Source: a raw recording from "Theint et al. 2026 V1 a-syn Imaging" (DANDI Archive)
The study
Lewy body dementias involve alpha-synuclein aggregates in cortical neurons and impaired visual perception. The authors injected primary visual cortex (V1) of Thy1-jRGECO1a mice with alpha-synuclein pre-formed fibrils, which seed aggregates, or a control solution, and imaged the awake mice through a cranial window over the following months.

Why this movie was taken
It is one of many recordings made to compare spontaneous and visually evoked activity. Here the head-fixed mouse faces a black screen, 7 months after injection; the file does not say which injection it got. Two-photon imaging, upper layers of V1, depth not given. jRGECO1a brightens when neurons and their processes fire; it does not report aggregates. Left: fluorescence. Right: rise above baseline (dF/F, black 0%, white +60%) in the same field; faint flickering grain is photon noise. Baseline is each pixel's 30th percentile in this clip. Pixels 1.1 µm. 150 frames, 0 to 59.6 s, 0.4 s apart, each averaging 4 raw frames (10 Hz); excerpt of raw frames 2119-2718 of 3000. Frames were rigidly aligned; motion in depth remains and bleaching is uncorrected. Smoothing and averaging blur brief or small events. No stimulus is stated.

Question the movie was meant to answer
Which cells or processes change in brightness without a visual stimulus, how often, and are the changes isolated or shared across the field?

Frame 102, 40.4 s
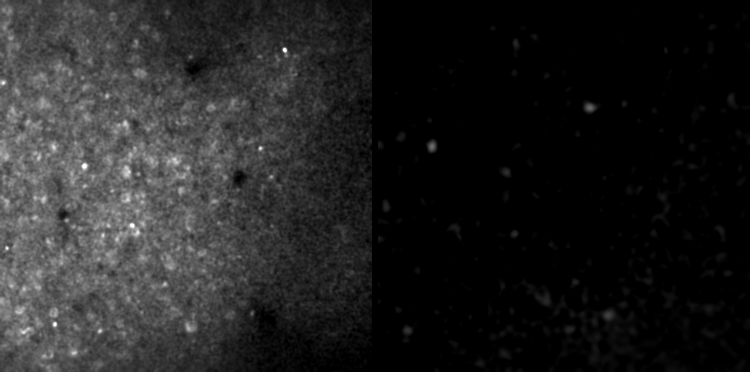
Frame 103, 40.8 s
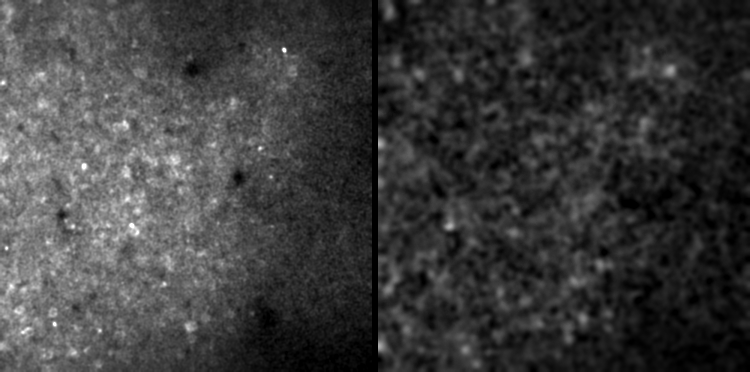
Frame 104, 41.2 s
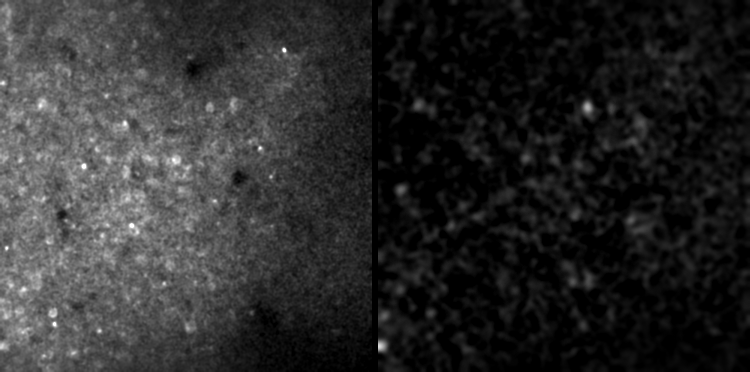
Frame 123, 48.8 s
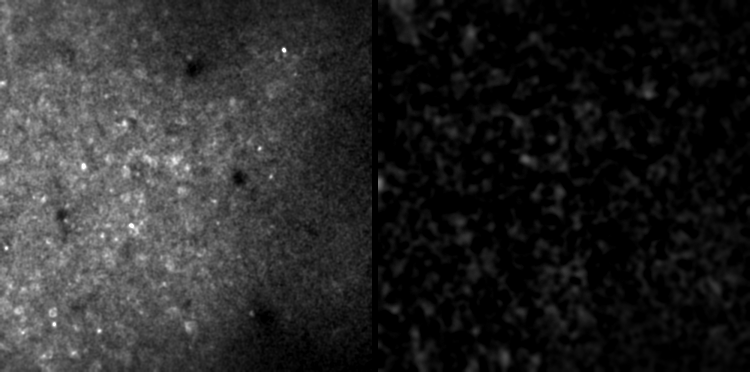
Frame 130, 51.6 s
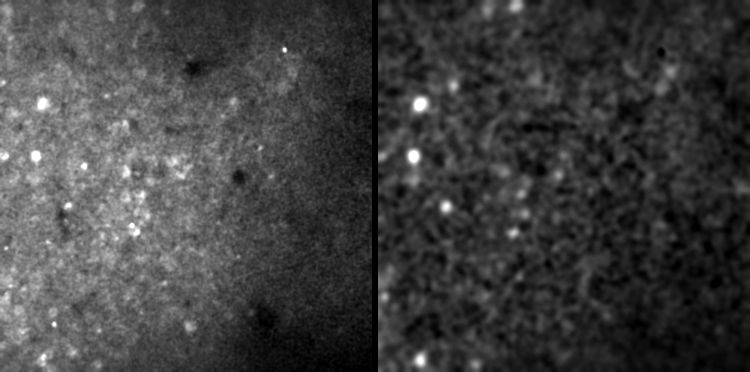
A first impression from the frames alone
A nearly identical five-site set is active at 38.8 s and again at 52.4 s. Seen in the contact sheets: the site above the left-hand vessel, the lower central punctum, two neighbours just above it and a strong site toward the side margin are all raised at 38.8 s, and apparently the same five places are raised at 52.4 s. Other sites active at 38.8 s are not shared, and 52.4 s has its own extra sites, so this is partial recurrence. The notes describe the two episodes separately and the summary reports almost no correlation between structures, which an average over the minute could give even if a small ensemble recurs. Recurring co-active ensembles without stimulus are known in mouse V1. Inference: these sites may share input or belong to one subnetwork. They may also simply be the most active sites, coinciding by chance, and the tissue was slightly displaced at the second episode.

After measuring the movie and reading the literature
Same V1 cell group fires together twice
In an awake mouse facing a black screen, 11 of 18 spots in visual cortex that lit up together did so again about 14 seconds later, far more than chance predicts; such recurring groups are already known, and this clip cannot say what drives them.

Limits first: behaviour was not available, only 600 of 3000 raw frames were, and there are two episodes. Tests over the whole population are mostly weak or negative. The claim is therefore narrow: a small group of cells in this clip was active together twice.

Awake visual cortex is never silent, and neurons that fire together once tend to do so again. Peaks found separately at 38.8 and 52.4 s fall on the same five places within about two pixels, with the same soma-sized outlines, one a clear ring. All five exceed three noise units together only in these episodes. They are not equally informative: the vessel site and the right neighbour are busy cells, while the margin cell has essentially two large transients in the minute, and both are these.

Choosing five sites after seeing both events invites coincidence, so I chose sites from the first event alone. Of 18, 11 were active again (61% against 11% at baseline), and the group's mean peaks at frame 132, which none of 2000 circular shifts or 2000 jitters of ±5 s reached. Four of the reader's five are in that group. Without them 7 of 14 sites recur, whichever neuropil ring is subtracted. The pair exceeds all 46 surrogate recordings. Against this, population-vector similarity ranks the pair only 10-15, and overlap counts reach P=0.036 at best and 0.73 at worst. A recurrence confined to a subset among about 200 sites would look like that, but this is inference.

Could the processing make it? Rigid alignment leaves at most 0.35 px of shift and no frames are duplicated. Averaging four frames blurs onset order within 0.4 s, so 'together' means to that precision, and cannot create activity at the same places 14 s apart. The clip's baseline percentile sets the scale, but annulus-subtracted traces from the left panel agree. Excerpting limits the count to two. Depth motion is unlikely: static structure does not brighten and few places dim, though sharpness falls at 51.2-51.6 s, just before the second episode, suggesting the animal moved; nothing similar precedes the first.

The cause is untested. Chance is now improbable, but repeated behavioural state could recruit the same cells, and I rate it equal to a local subnetwork. Comparable recurrence passes calibrated testing in 4 of 5 other movies, so nothing ties it to pathology. The same cells could not be followed to the 2-month session.

Recurring spontaneous ensembles in awake mouse V1, exceeding shuffles, are described in PMC8376248. The source preprint could not be opened. A sound observation of an ordinary phenomenon.

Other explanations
1. Chance overlap of the busiest sites: for, two of the five are often active, and most population-wide and overlap tests are not significant. Against, held-out template 0/2000 for both nulls, 7 of 14 other sites recur, best pair above all 46 surrogates. About 0.05.
2. Focus or motion artefact: for, sharpness dip at 129-130 just before event 2, background correlation 0.094 near the top of its range. Against, normal sharpness at 97-98 and 131-133, no dip before event 1, static structure unchanged, few negative peaks. About 0.03.
3. Behavioural state (running, whisking, arousal) re-recruiting the same cells: for, the dip before event 2 and mild field brightening (global z 1.0 at 97, 2.6 at 130). Against, group-global correlation only 0.18, no dip before event 1. Cannot be tested without behaviour. About 0.45.
4. Synuclein-driven abnormal synchrony: no evidence; injection unknown, comparable recurrence in 4 of 5 other movies. About 0.03, as a possible contributor to the above.

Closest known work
Nearest: PMC8376248 (opened in passages), Long-term stability of cortical ensembles. Same: awake mouse V1, two-photon, spontaneous activity, ensembles defined by recurring similar coactivation vectors, more numerous than in shuffles, partial membership; cites earlier reports of spontaneous V1 ensembles. Differs: GCaMP6, static blue screen rather than black, 5-min sessions, locomotion measured, no synuclein. Left as new: only this instance, in jRGECO1a and in a synuclein study with unknown treatment.
PMC8643497 (opened in passages): synuclein fibrils, awake S1; pairwise correlation raised during whisking, not when stationary. Differs: area, striatal seeding, pairwise measure.
PMC4338011 (not opened; abstract opening only): spontaneous ensemble patterns in mouse V1, awake versus anaesthetised.

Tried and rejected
Population-vector similarity over all sites: weak, since stronger pairs such as 101/118 are dominated by one cell at (53,147). Overlap counts: threshold-dependent, mostly not significant. First segmentation excluding both events missed the margin cell (nearest site 8.5 px away), hence the held-out template. Matching cells to the 2-month movie failed. The raw 29 of 45 templates at P<0.05 was not taken at face value: at site level 37.5% of real templates reach P<0.01, against 0.9% for circular and 7.5% for jittered surrogates, so slow co-modulation explains part. My first draft said all five lay in the 18-site template and that all five other movies repeat; checks corrected these to four, and 4 of 5.

